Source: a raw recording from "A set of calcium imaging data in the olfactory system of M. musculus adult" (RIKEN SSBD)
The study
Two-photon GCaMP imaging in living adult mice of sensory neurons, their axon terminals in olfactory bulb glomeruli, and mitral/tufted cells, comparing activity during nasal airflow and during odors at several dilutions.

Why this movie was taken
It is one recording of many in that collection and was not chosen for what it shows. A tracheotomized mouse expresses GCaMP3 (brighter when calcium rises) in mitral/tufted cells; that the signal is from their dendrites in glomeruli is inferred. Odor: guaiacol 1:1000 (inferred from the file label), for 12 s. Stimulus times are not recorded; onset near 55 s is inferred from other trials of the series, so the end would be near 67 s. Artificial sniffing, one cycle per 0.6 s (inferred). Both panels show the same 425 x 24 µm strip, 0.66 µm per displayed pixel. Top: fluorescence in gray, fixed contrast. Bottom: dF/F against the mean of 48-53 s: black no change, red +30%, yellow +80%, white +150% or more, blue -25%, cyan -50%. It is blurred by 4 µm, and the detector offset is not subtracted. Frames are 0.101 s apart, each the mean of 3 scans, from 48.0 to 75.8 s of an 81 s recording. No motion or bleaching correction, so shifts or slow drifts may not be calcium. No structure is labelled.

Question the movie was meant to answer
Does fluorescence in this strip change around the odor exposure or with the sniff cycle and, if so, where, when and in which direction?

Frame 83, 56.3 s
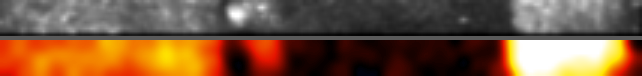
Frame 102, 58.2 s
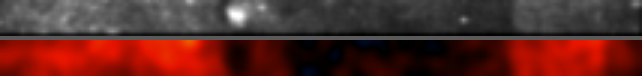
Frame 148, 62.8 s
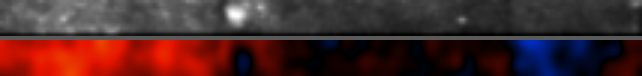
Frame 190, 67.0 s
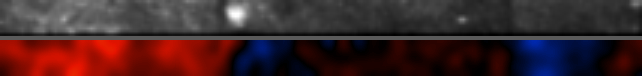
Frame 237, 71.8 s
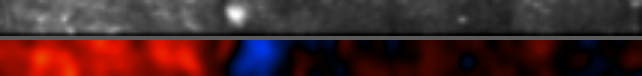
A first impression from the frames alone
The most strongly excited unit switches to suppression during the odor and loses its airflow rhythm. Seen: this patch exceeds 150% by 55.9 s, falls through 58.2 s and sits 5-10% below its pre-odor mean from about 59.4 s to about 70 s. Its sniff ripple nearly disappears while the wide group still follows every sniff. Established: strong, prolonged odor can desensitize or depolarization-block sensory neurons, and intraglomerular inhibition can curb mitral/tufted firing. Inference: losing the airflow response as well as the odor response suggests that the shared sensory input has been silenced, rather than simple adaptation to odor. Inhibition or after-hyperpolarization of the output dendrites remains possible.

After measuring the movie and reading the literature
Strongest odor responder falls quiet mid-odor
In all four recordings of one spot in a mouse's smell-relay layer, the patch that responds most strongly to a concentrated odor goes quiet within about four seconds and loses most of its pulsing with nasal airflow, then comes back a few seconds after the odor should have ended; why is not tested.

Not testable here, and said first: whether the sensory axons fall silent. No terminal recording, dilution series, inhibition block or clean-air trial was offered, and the probable source paper could not be read. All counts below are four trials of one patch in one field.

Mitral and tufted cells relay smell from glomeruli to the brain. In this tracheotomized mouse air is drawn through the nose about 1.7 times a second, and some patches pulse with that flow even without odor. The first reader saw the strongest guaiacol responder dim below rest and nearly stop pulsing.

The pixels confirm this in 4 of 4 trials. In the main movie the patch rises 2.7-fold above baseline, then averages 10.6% below it at 60-67 s; the other trials reach -22 to -27%. The main movie is the weakest: 71% of its frames in that window lie below the usual pre-odor range, against 100% in the others. The sniff ripple shrinks by 83-90% in 4 of 4, while the left group keeps pulsing. It is not abolished: a small remnant with its own timing persists in 4 of 4.

Could the excerpting or averaging have made it? The display gamma was undone. Averaging three scans treats all windows alike, and the left group's ripple survives it. The baseline is a mean of 48-53 s, so sniff ripple is in the reference but cannot create a sustained one-patch fall. The detector offset makes percentages too small. Drift is at most about 1.3 pixels; focus cues change in two trials but in opposite directions.

Above the adjacent gap, the patch falls to 6.1-6.7 units in every trial from 11.8-18.6 units (derived), as if reaching a floor. Activity returns about 4-6 s after the inferred odor end with a larger ripple, close to the left group's timing, within 13-19 degrees in 4 of 4. My earlier claim about the size of the timing change from before odor is withdrawn: it depends on the assumed sniff frequency.

Reduced sensory drive is my first choice, at about 50%. Silencing by odor and mechanical stimuli is known in OMP-knockout receptor neurons, but heterozygous cells resisted. Bulbar inhibition, about 30%, is supported by suppression and polarity switches seen only in output glomeruli. Nerve block reportedly spares bulb rhythm. A second patch loses its rhythm only after the odor in 4 of 4, so more than one route exists. The reader's "silencing rather than adaptation" cannot be told from these data, since shared transduction would let adaptation remove both responses.

The nearest paper opened, PMC8474650, reports adapting and suppressed output glomeruli. What may remain new is the within-exposure sequence in one patch. I score it a repeatable new case of strong-odor adaptation, mechanism open.

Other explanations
Intraglomerular, lateral or presynaptic inhibition: about 0.30. FOR: suppression, polarity switches and on/off responses occur in mitral/tufted but not input glomeruli; inhibition is proposed to make sensitive glomeruli non-monotonic. AGAINST, weakly: it must last over 10 s and cut ripple by 83-90% in this patch while the left group keeps its own.
After-hyperpolarization or depolarization block of the mitral/tufted cells: about 0.15. FOR: the small patch (x 250-280) keeps a strong ripple during the odor but loses most of it, and drops 18-27%, after the inferred odor end in 4 of 4 trials. So airflow rhythm can be lost by another route and timing. AGAINST: depolarization block alone should not lower calcium below rest.
Motion, focus, bleaching or display: about 0.05. FOR: dot contrast changes in 2 of 4 trials, and an opposite-sign rim lies at x 620-640. AGAINST: those contrast changes have opposite signs while the dip has one sign in 4 of 4; neighbours do not dim; the dip reverses.
Timing error: stimulus times are inferred. The left group's odor response lasting to about 67 s argues that odor was present during most of the dip; the last 4-6 s of it fall after the inferred end.

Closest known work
NEAREST OPENED: PMC8474650, opened by search terms: mitral/tufted glomeruli imaged with calcium sensors adapt more than their inputs, with some suppression, on/off responses and polarity switches. Differs: 3 s pulses; the switch is across repeats, not within one exposure; loss of airflow rhythm not reported in the passages read. Left as possibly new: strong excitation, then below-baseline fall with an 83-90% smaller sniff ripple within one 12 s exposure, then large sniff-locked return (one patch, 4 of 4 trials).
PMC7198493, opened by search terms: OMP-knockout receptor neurons burst, then are silenced by repeated odor or mechanical stimuli; not bulb output, and heterozygous cells resisted.
PMC11908152, opened: sensitive mitral/tufted glomeruli respond less at high concentration, stated not to be rapid adaptation.
PMC4585128, opened by search terms: reduced responses after 30 s odor, peripheral origin; tested after exposure.
PMC3166066, opened by search terms: nerve block spares respiration-locked bulb firing; bears against the peripheral reading.
PMC4672005, PMC7335155, PMC7378796: opened by search terms, no match in passages read.
NOT OPENED: Lecoq et al. 2009, PMC6666444, not in the open collection. Citing papers describe peripheral fast adaptation to high odor concentration in rat, recorded as local field potentials. It may be closer than anything opened.

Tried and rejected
Rejected as causes: duplicate frames, saturation, in-plane drift and a consistent focus shift, bleaching (neighbours do not dim and the patch recovers).
Narrowed: "ripple lost" became "reduced by 83-90%", since a remnant exceeds null and gap in absolute units in 4 of 4.
Withdrawn: my earlier figures of 58-78 degrees between pre-odor and odor timing, and 2-9 degrees after. They assumed one fixed sniff frequency across some 20 s; allowing 1.660-1.668 Hz moves the pre-odor difference to 39-94 degrees and the shift from pre-odor to return to 24-110 degrees. Its direction is the same in 4 of 4, but its size is not established. Only same-time comparisons are kept. A larger, slower calcium signal could also change phase.
Not unique: the small patch loses airflow ripple after the odor.
Ten searches found no report of the full sequence in what could be read.

